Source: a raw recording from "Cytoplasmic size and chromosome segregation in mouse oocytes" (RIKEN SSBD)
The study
The authors ask whether the volume of the cytoplasm affects spindle function and chromosome segregation in mouse oocytes. They artificially halve or double the cytoplasm and film control oocytes alongside.

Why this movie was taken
It is one of many confocal time-lapse recordings of single oocytes in meiosis I, made to compare cytoplasmic sizes. Whether this oocyte is halved, doubled or a control was not recorded, nor was its stage at the first frame. Left panel: fluorescence, a maximum projection of 11 planes 4 µm apart, so depth is lost. Green (EGFP channel) is probably spindle microtubules and magenta (mCherry channel) probably chromosomes; both are inferred, as the archive names no markers. Right panel: transmitted light, middle plane only. There are 200 frames about 5.03 min apart, from 0 to 1000 min; 7 are missing and black. Scale 0.119 µm per pixel, field 53 µm, so the whole cell may not fit. Jumps of the whole field are probably the microscope re-centring. Images are smoothed, with gamma 0.8 and fixed contrast; bleaching is uncorrected. No treatment during filming is stated.

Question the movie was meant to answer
How do the signals in the two fluorescence channels change in shape, arrangement and position over time in this oocyte, for comparison with oocytes of other cytoplasmic sizes?

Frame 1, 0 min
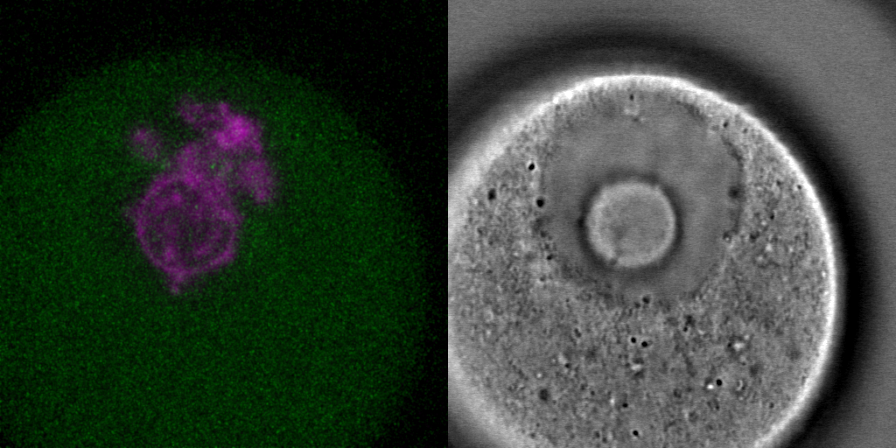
This is a fully grown mouse oocyte, which must carry out meiosis I with an unusually large cytoplasm and without centrioles. Such oocytes wait in prophase I with a large nucleus, the germinal vesicle. When CDK1 activity rises, the nuclear envelope breaks down, microtubules from many acentriolar organizing centres build a spindle around the paired homologues, and actin moves it to the cortex so that one chromosome set can leave in a small polar body. The experiment asks whether cytoplasmic volume, which sets the supply and dilution of spindle and checkpoint components, alters this process.

This oocyte is still in prophase I. Its germinal vesicle is intact, a smooth, organelle-free compartment about 24 µm wide that excludes the granular cytoplasm and holds one large nucleolus. The chromatin (presumed mCherry marker) forms a shell around the nucleolus, with more clumps toward the nearby cortex. This resembles the surrounded-nucleolus state, which in other work marks transcriptionally quiet, meiotically competent oocytes. The presumed microtubule reporter is diffuse, with no spindle or bright organizing centre. The nucleus lies close to the cortex. The visible cell looks smaller than a typical 70–80 µm oocyte, which might suggest halving, but the cropped field and uncertain optical plane leave that open.

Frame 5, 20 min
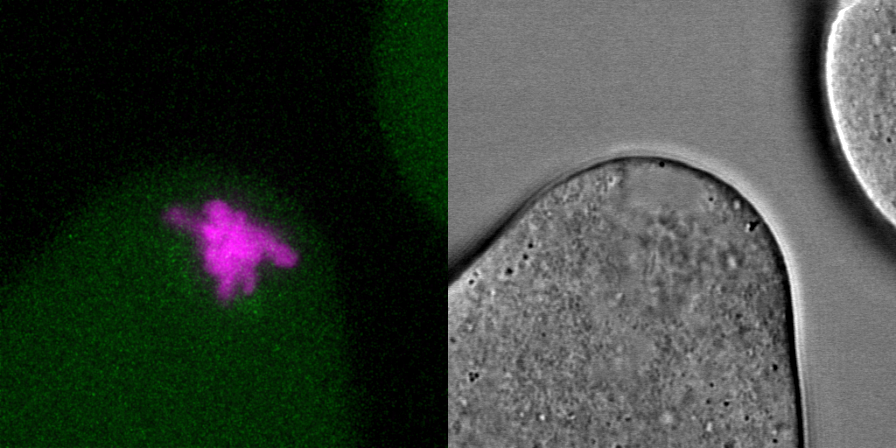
The oocyte has left prophase arrest and entered meiosis I. Germinal vesicle breakdown happens mostly in the first five minutes: the nucleolus vanishes from view, the smooth nuclear boundary dissolves, and by 10 min granular cytoplasm fills most of the former nucleus. An organelle-poor pocket under the cortex at 20 min is probably leftover nucleoplasm. High CDK1 activity, which in other work disassembles the lamina, pores and nucleolus, is the likely driver.

As its nucleolar support goes, the chromatin ring shrinks from about 12 to 7 µm, then collapses by 10 min into a compact clump with protruding arms, probably condensing bivalents. Its brightening fits compaction, though a focus shift may contribute. The presumed microtubule reporter remains diffuse, so no spindle is evident.

The cell also changes from round to tapered, perhaps through cortical softening or contact outside the field. It now runs well beyond the field, so the earlier hint of halving is weakened.

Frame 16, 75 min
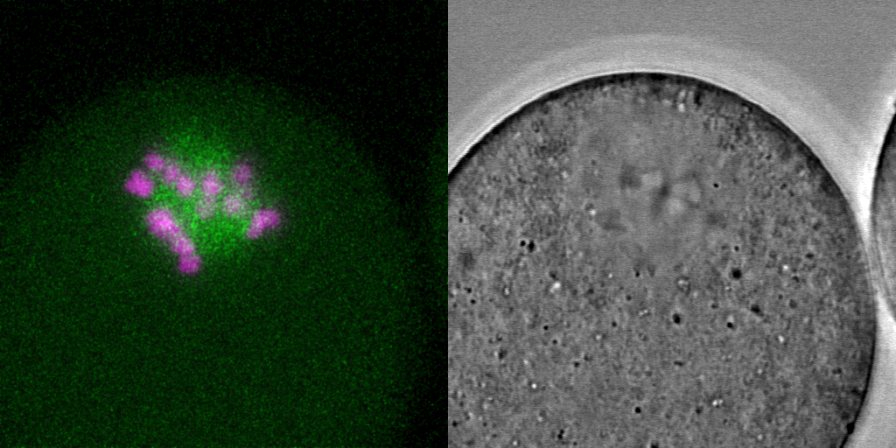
The oocyte is now building its meiotic spindle around the chromosomes, having reached early prometaphase I. Microtubules (presumed EGFP marker) first thicken at about 30 min as patches flanking the still-compact chromatin, then surround it by 40–50 min. In other mouse oocytes, acentriolar organizing centres and chromosome-generated RanGTP drive this local assembly; no discrete organizing centres are resolved here.

From about 50 min the clump loosens, and by 75 min it has separated into distinct bodies, probably bivalents, spread across some 18 µm, up from about 11 µm at 30 min. Many lie around the rim of a rounded microtubule mass with no clear poles. This fits the known step in which growing microtubules push chromosomes to the spindle surface before bipolar alignment, though the projection hides their depth.

The cell re-rounds by about 40 min. Its visible arc suggests a diameter near 56 µm in this plane, so halving is more plausible than I last judged, but still unproven.

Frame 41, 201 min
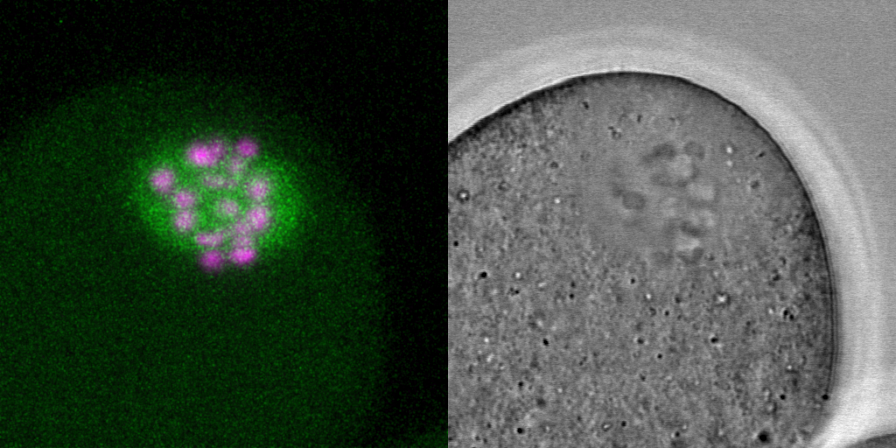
The oocyte turns its rounded microtubule mass into an elongated, probably bipolar spindle and gathers its bivalents toward the middle. The mass is nearly round until about 80 min, with bivalents over its surface. By 95 min it is already oval, about 16 by 11 µm, while the bivalents still ring it, and by 116 min it is about 20 by 12 µm. It reaches its greatest length, 22–23 µm, between 141 and 161 min, when it has blunt ends and the bivalents lie in a loose central band about 10 µm deep. In other mouse oocytes, kinesin-5 and sorting of organizing centres drive this slow elongation, while kinesins on chromosome arms help bring bivalents to the equator.

By 181 min the bivalents look spread over a rounder patch, and at 201 min they form a ring-like array inside a still-oval spindle that now projects to only about 19 µm. The spindle has probably tilted toward the viewing axis, showing the prometaphase belt more face-on, though real loss of alignment is possible. No tight metaphase plate or segregation is visible.

The spindle remains 4–7 µm beneath the cortex. The cell is tapered again, but its projected arc still fits about 54 µm.

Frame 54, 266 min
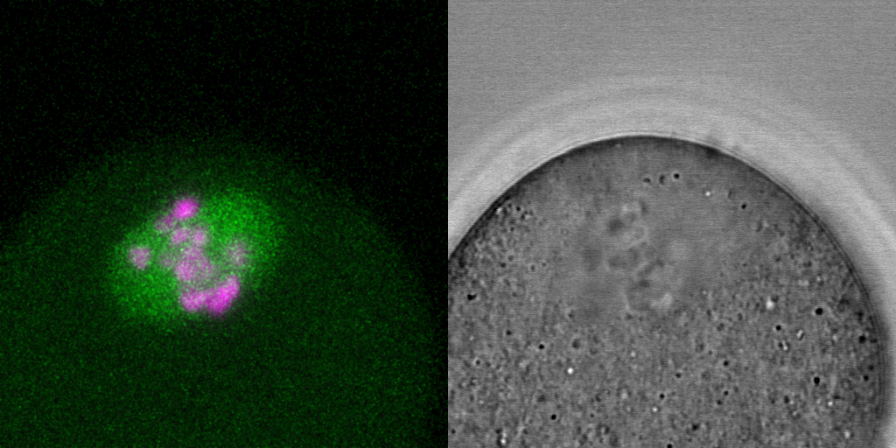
The oocyte is still in prometaphase I, trying to bring its bivalents to the spindle equator without yet holding them all there. The microtubule body stays a blunt barrel about 21 µm long. The array of bivalents narrows from the open ring at 201 min to a loose cross-band by 231 min, and its long axis swings to a different slope by 246 min. This supports spindle tilting, although the whole cell may have rolled too.

Alignment remains unstable. At 246 min two bivalents lie off the band, the array looks broader again at 256 min, and at 266 min most form a band about 6 µm wide while one stands some 6 µm toward one pole and a fainter one lies on the opposite side. Probably their kinetochore–microtubule attachments are still being corrected; projection could exaggerate the scatter.

No homologues separate, and the spindle has not clearly approached the cortex. The re-rounded cell again fits a 50–60 µm section, without proving halving.

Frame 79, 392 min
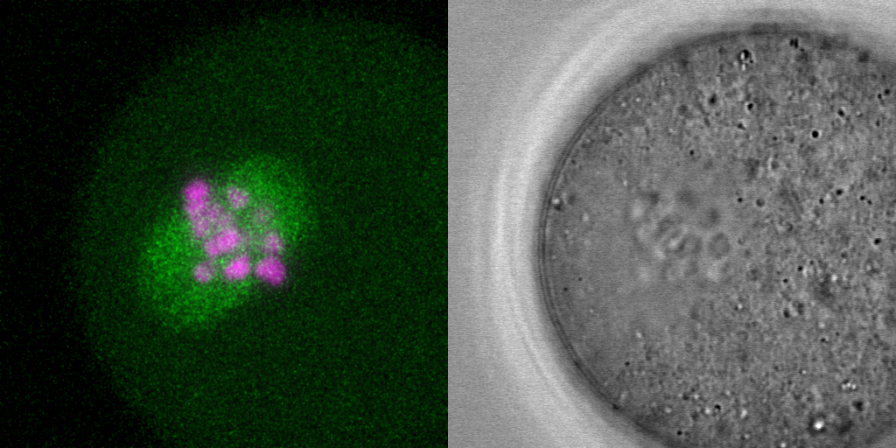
The oocyte gathers its bivalents into their tightest equatorial band so far, then repeatedly fails to hold them there, so it remains in late prometaphase I without a stable metaphase plate. By 286 min the bivalents have moved back toward the equator, and by 307 min they form a band about 6 µm deep across a clearly elongated, bipolar spindle 21 µm long. Over the next hour the band fluctuates. It loosens to about 8 µm at 342 min and tightens again to under 7 µm at 357 min, so alignment is lost and regained. Wider scatter starts at about 367 min, when one bivalent stands toward a pole, and at 392 min several lie on both sides of the equator, spanning about 10 µm along the axis.

The slightly shorter spindle at 372 min suggests some tilt, but at 392 min it is about 21 µm long again, so tilt alone explains the scatter poorly. Probably kinetochores are still releasing and remaking attachments, which could keep the checkpoint active.

No homologues separate. The edge of the spindle stays 5–8 µm from the cortex, in organelle-poor cytoplasm. The projected cell outline fits 56–57 µm almost throughout, modestly strengthening the case for halving.

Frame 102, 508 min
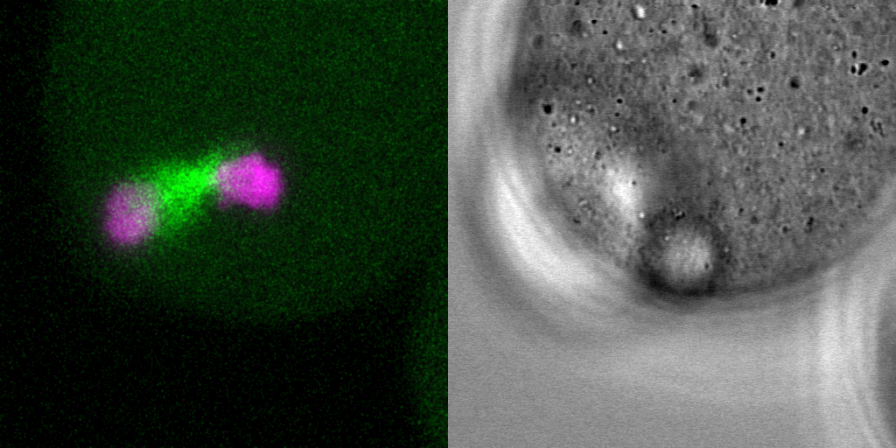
The oocyte satisfies or overrides its checkpoint, separates its homologues and begins expelling one set in a polar body. By 407–412 min the bivalents return to an equatorial band, which stays about 7–8 µm deep with uneven edges. They are still joined there at 462 min, but at 467 min they have split into two sets about 12 µm apart, so anaphase began within those five minutes, roughly 7.6 h after nuclear breakdown. Probably APC/C activated separase, which cut arm cohesin. One chromosome stands poleward of its set, but no bridge or laggard remains visible by 487 min.

The cortex already bulges over one set at 467 min. At 472 min it carries a rounded protrusion with a smaller, granule-bearing sphere beside it, probably a cortical bleb. By 477 min microtubules have concentrated between the sets into a bright midzone, and both sets then compact. By 508 min the midzone tapers near the shadowed cleft beside a roughly 20 µm protrusion. The dimmer set probably lies in this forming polar body, although the out-of-focus boundary leaves complete abscission unproven.

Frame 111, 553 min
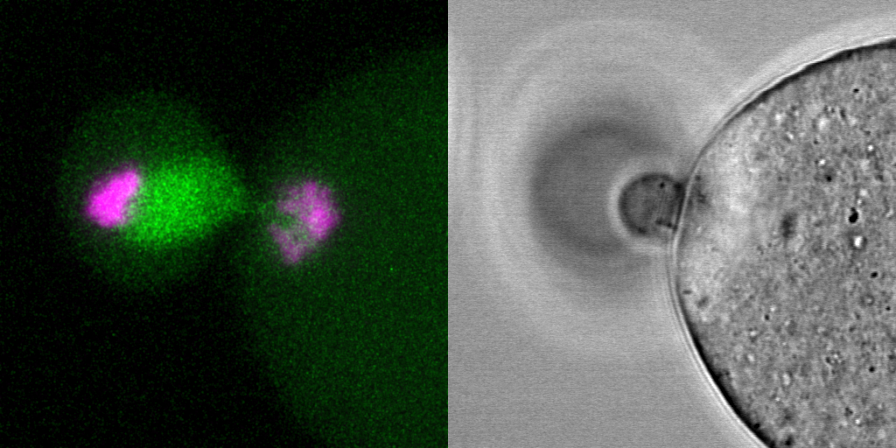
The oocyte completes polar body expulsion apart from a thin connection, and its own chromosomes begin moving toward meiosis II. The cleavage furrow squeezes the midzone microtubules into a bright, narrow node by 523 min, probably the midbody. The chromosome sets, about 15 µm apart at 508 min, lie about 25 µm apart by 523 min, then change little; the cell's roll into profile accounts for part of this.

The microtubules end up unevenly shared. The polar body, about 22 µm wide, keeps a dense mass between its compact chromosomes and the neck, whereas the oocyte-side bundle shrinks until only a faint thread crosses the neck at 553 min. Abscission is therefore still unproven.

The retained chromosomes stay clumped until 543 min, then loosen by 553 min into a ragged ring about 9 µm across, with no clear spindle. In other mouse oocytes, CDK1 activity rises again without interphase, and probably does here.

The small sphere has no evident chromosomes, supporting a bleb. The oocyte's 50–55 µm section still fits halving.

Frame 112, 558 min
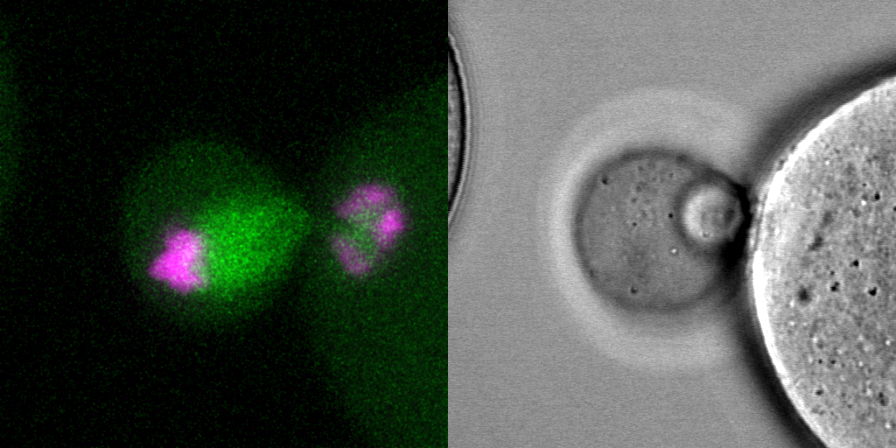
The oocyte is probably starting to build its meiosis II spindle. Its retained chromosomes open further into a ring about 8 by 11 µm, and the presumed microtubule reporter now shows faintly within the ring's hollow centre. This echoes early prometaphase I, when growing microtubules spread the bivalents around their surface. Chromatin-driven nucleation under rising CDK1 activity is the likely cause, although a roll of the cell could be showing the ring more face-on.

The polar body keeps its dense microtubule mass, which tapers toward the neck, while its chromosomes stay compact but turn lobed, through slight loosening or rotation. The thread across the neck is no longer visible, which fits severing of the midbody but doesn't prove it, as the connection may be too dim. The two sets remain about 23 µm apart.

Now in focus, the polar body is a rounded cell about 20 µm wide. No zona pellucida is evident around it or the oocyte; zona removal would fit micromanipulation, but does not distinguish halved from doubled or control cells.

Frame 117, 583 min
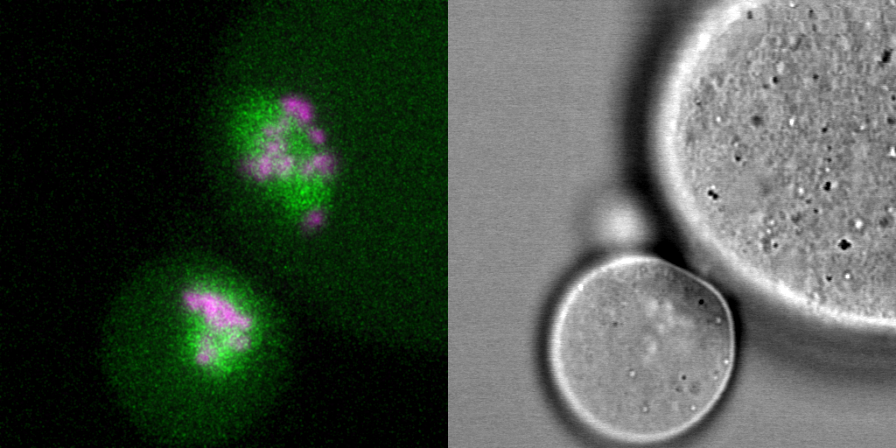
The oocyte is now clearly assembling its meiosis II spindle, strengthening the earlier guess. Its microtubules fill the hollow chromosome ring by 568 min, and by 573 min the ring has resolved into separate bodies, presumably sister-chromatid pairs, around and across a rounded mass. By 578–583 min that mass lengthens to about 17 µm just beneath the cortex, roughly parallel to it in projection. One chromosome sits at its far end and no metaphase plate has formed, so attachments are probably still being sorted. Chromosome separation is no longer explained by rolling alone.

The polar body remodels its microtubules too. Its dense neck-side mass disperses by about 568 min, and a brighter patch gathers against the chromosomes by 573–583 min as their clump opens into lobes. Probably it inherited active CDK1 and chromatin-driven nucleation, but it forms no evident bipolar spindle. As the cells roll, the chromosome-free sphere appears as a separate round body about 7 µm wide, perhaps a detached cortical fragment.

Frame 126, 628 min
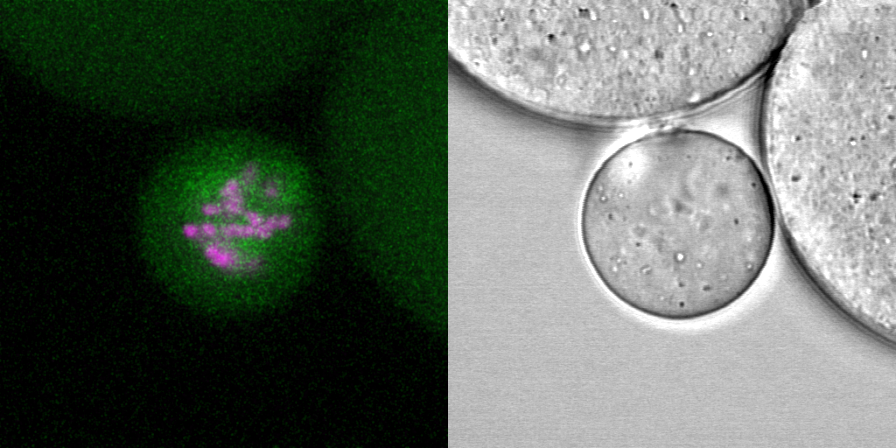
The two daughters of meiosis I now diverge: the oocyte organizes its meiosis II spindle, while the polar body's microtubule mass weakens without becoming a spindle. By 598–603 min the oocyte's chromosomes cluster more toward the middle of a roughly 19 by 9 µm spindle lying about 3 µm beneath the cortex, with microtubules extending beyond them, although outliers remain. This fits congression in prometaphase II. As the field shifts onto the polar body the spindle slides out of view, last seen at the edge at 618 min, so its absence at 628 min is not disassembly.

In the polar body, the chromosome clump opens by 593 min into separate bodies. Its microtubule mass is at its densest at 583–588 min, about five times the surrounding cytoplasm, and falls by 613 min to nearly three times. At 628 min a broad, pole-less patch about twice the cytoplasmic level still surrounds elongated chromosomes in strands and clusters across about 13 µm. They stay condensed with no evident nucleus, so the polar body has probably not returned to interphase. Chromatin-driven nucleation probably continues there at a lower level, as the small cell exhausts or inactivates what it inherited.

A second large, reporter-bearing cell, probably another oocyte, now touches the polar body; such contacts could explain the earlier tapering.

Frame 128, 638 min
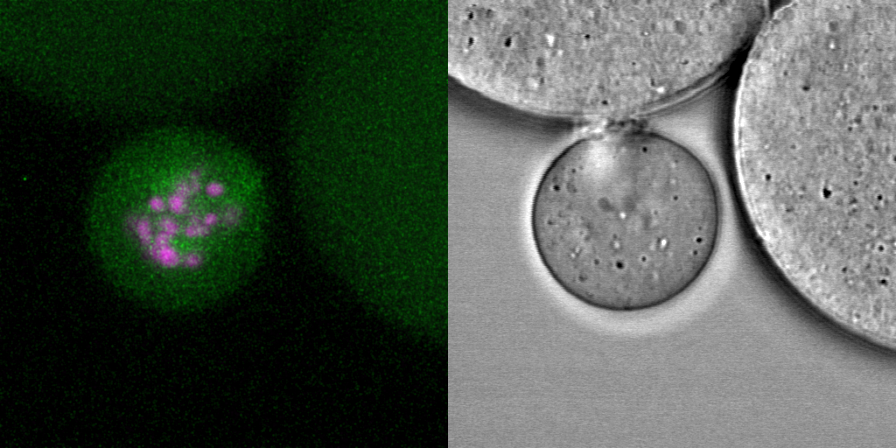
The polar body keeps its chromosomes condensed and dispersed without a bipolar spindle, but their arrangement changes abruptly. The elongated strands seen at 628 min persist through 633 min. By 638 min they appear as more than a dozen rounded, mostly separate bodies, with one denser cluster, over nearly the same 13 µm. The polar body also loses contact with the second large cell and its cytoplasmic granules are rearranged, so it has probably rolled, turning chromosomes end-on and separating ones that overlapped in projection. Further compaction or loss of microtubule links between neighbours could add to this, but five minutes favours rotation.

The microtubule reporter remains about twice as strong in a patch around the chromosomes as in the cytoplasm, with no bundles or poles, so a weak microtubule cloud persists but nothing visible pulls them toward an equator. With no nucleus evident, they probably remain in an M-phase-like state. The polar body still touches the oocyte above it, where rough material comes into view. This may be a neck remnant or cortical fragments, but neither it nor the contact shows whether abscission is complete. The oocyte's own spindle remains out of view.

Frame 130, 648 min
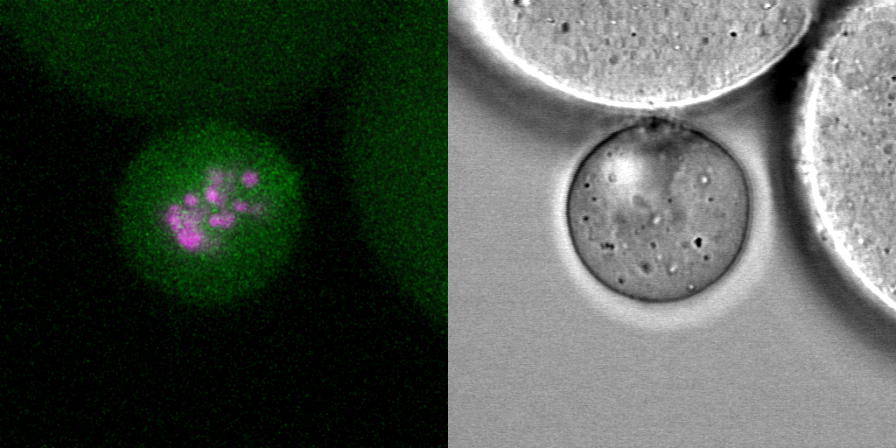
The polar body keeps its chromosomes condensed and scattered, with no bipolar spindle or nucleus, so an M-phase-like state remains the likeliest reading. Most chromosomes hold a recognizable pattern relative to one another, but by 648 min the array narrows across its short axis from about 10 to 9 µm, while its length stays near 13 µm and one cluster looks denser. The cell's granules rearrange as its width stays near 22 µm, which suggests that the chromosomes are being turned with the rolling polar body and not sorted within it. A weak microtubule patch still surrounds them, about twice the cytoplasmic level and strongest near the dense cluster. It may tether neighbouring chromosomes, but it has no poles with which to align them.

The rough material stays against the polar body as a thin gap opens beneath the oocyte above, so it is probably a neck remnant or cortical debris attached to the polar body. The gap makes separation more plausible, but part of it could reflect the different plane now in view, and a thin tether could remain. The other large cell also drifts farther away.

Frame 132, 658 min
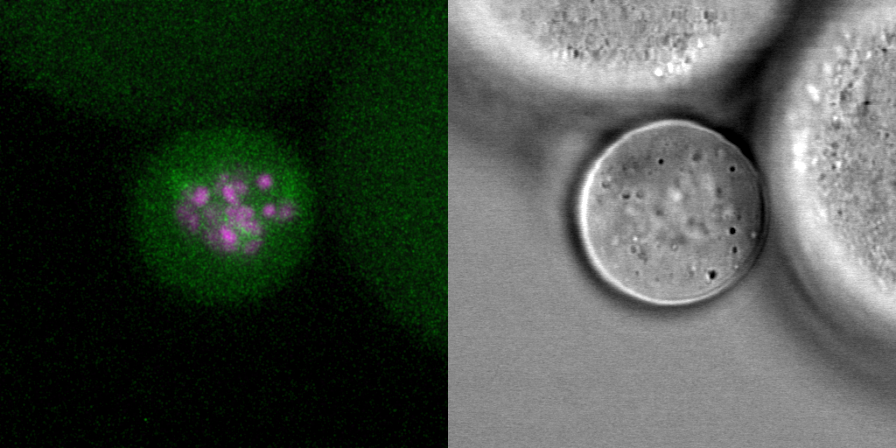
The polar body still keeps its chromosomes scattered without a bipolar spindle, but their texture now makes an M-phase-like state less certain. By 653 min the dense cluster has spread, and by 658 min about half a dozen bright foci sit within dimmer chromatin signal, over roughly 14 by 10 µm compared with 13 by 9 µm before. The granules change completely while the cell stays about 22 µm wide, so rolling and a focus shift, which blur chromosomes and uncover overlaps, remain the simplest explanation. Early decondensation is possible, since mouse interphase chromatin keeps bright centromeric foci, but no nuclear boundary is visible.

The microtubule reporter keeps its patch around the chromosomes, about twice the cytoplasmic level and little changed since 628 min. This persistence favours continued M-phase-like nucleation over a return to interphase, although the patch has no poles and sorts nothing visibly.

The gap beneath the oocyte above looks wider and the rough material disappears, but the changed plane could account for both, so complete abscission remains unproven. The other large cell now lies close again.

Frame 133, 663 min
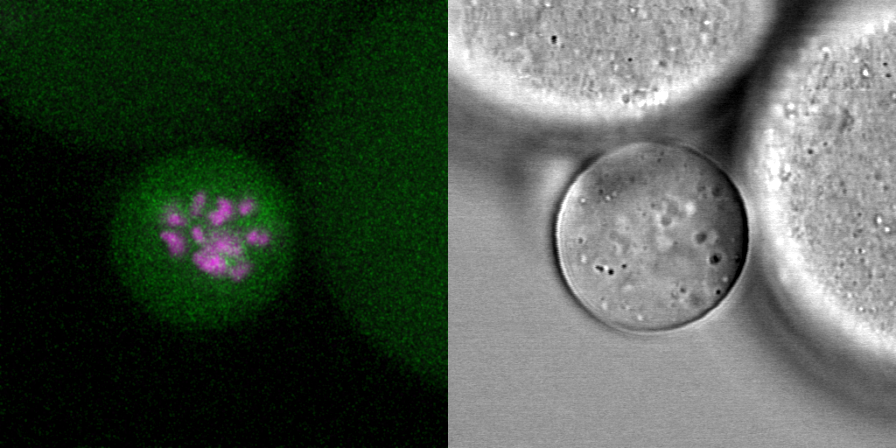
The polar body's chromosomes are still condensed, so the possible early decondensation I raised at 658 min now looks unlikely. The dim chromatin around the bright foci gives way to about a dozen sharply bounded bodies, some short and elongated, with a denser cluster on one side. Chromatin would hardly decondense and recondense within five minutes, so a changed view of the same chromosomes, through rolling or focus, better explains the softer texture. They still span about 14 by 11 µm, and with no nuclear boundary, an M-phase-like state again fits best.

The microtubule reporter still surrounds the chromosomes at about twice the cytoplasmic level, strongest within the dense cluster. Because it has held this level for half an hour, it is probably a real, weak product of chromatin-driven nucleation. It forms no poles or bundles, so the chromosomes stay loosely held together but unaligned.

The cell keeps its round outline, about 22 µm wide, while its granules rearrange again, supporting continued rolling. A narrow gap still separates it from the oocyte above, and no tether is visible in this plane.

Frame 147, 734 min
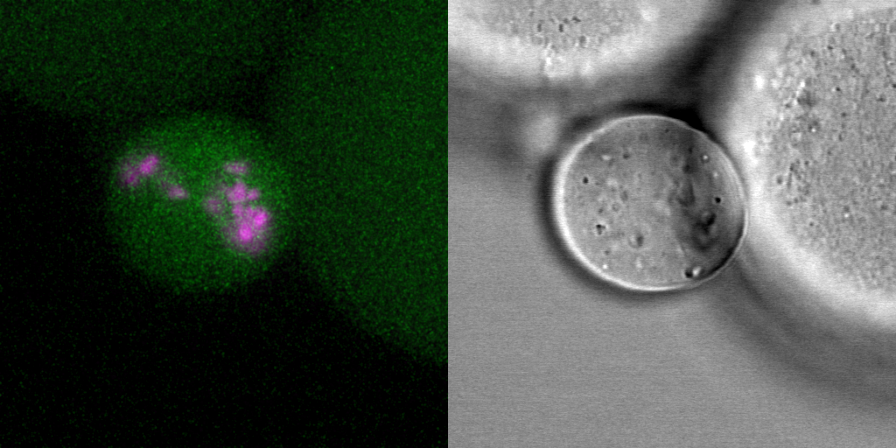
The polar body's chromosomes split into two unequal groups as its remaining microtubules fade, so they are probably now moving relative to one another and not just being turned with the cell. Between 673 and 688 min a small set of a few bodies stands apart from the main cluster, and from 698 min a clear gap separates them. Their centres move from about 8 µm apart at 698 min to about 11 µm at 734 min, when the minor set lies near the cortex with one body trailing in the gap. The whole array now spans nearly 20 µm, well beyond its earlier 13–14 µm. Rolling, which the changing granules still suggest, could have hidden part of this separation in projection.

Over the same period the microtubule patch drops from about 2.1 to 1.6 times the cytoplasmic level, so losing it may release chromosomes that it had held together. This doesn't look like anaphase: the sets are very unequal, there is no spindle or midzone, and no furrow forms. Cytoplasmic flow or cortical pulling on increasingly unanchored chromosomes is my best guess. The chromosomes remain condensed with no evident nucleus, still suggesting an M-phase-like state.

A reporter-rich patch, probably its meiosis II spindle, enters view at the edge of the oocyte above at 719 and 729 min.

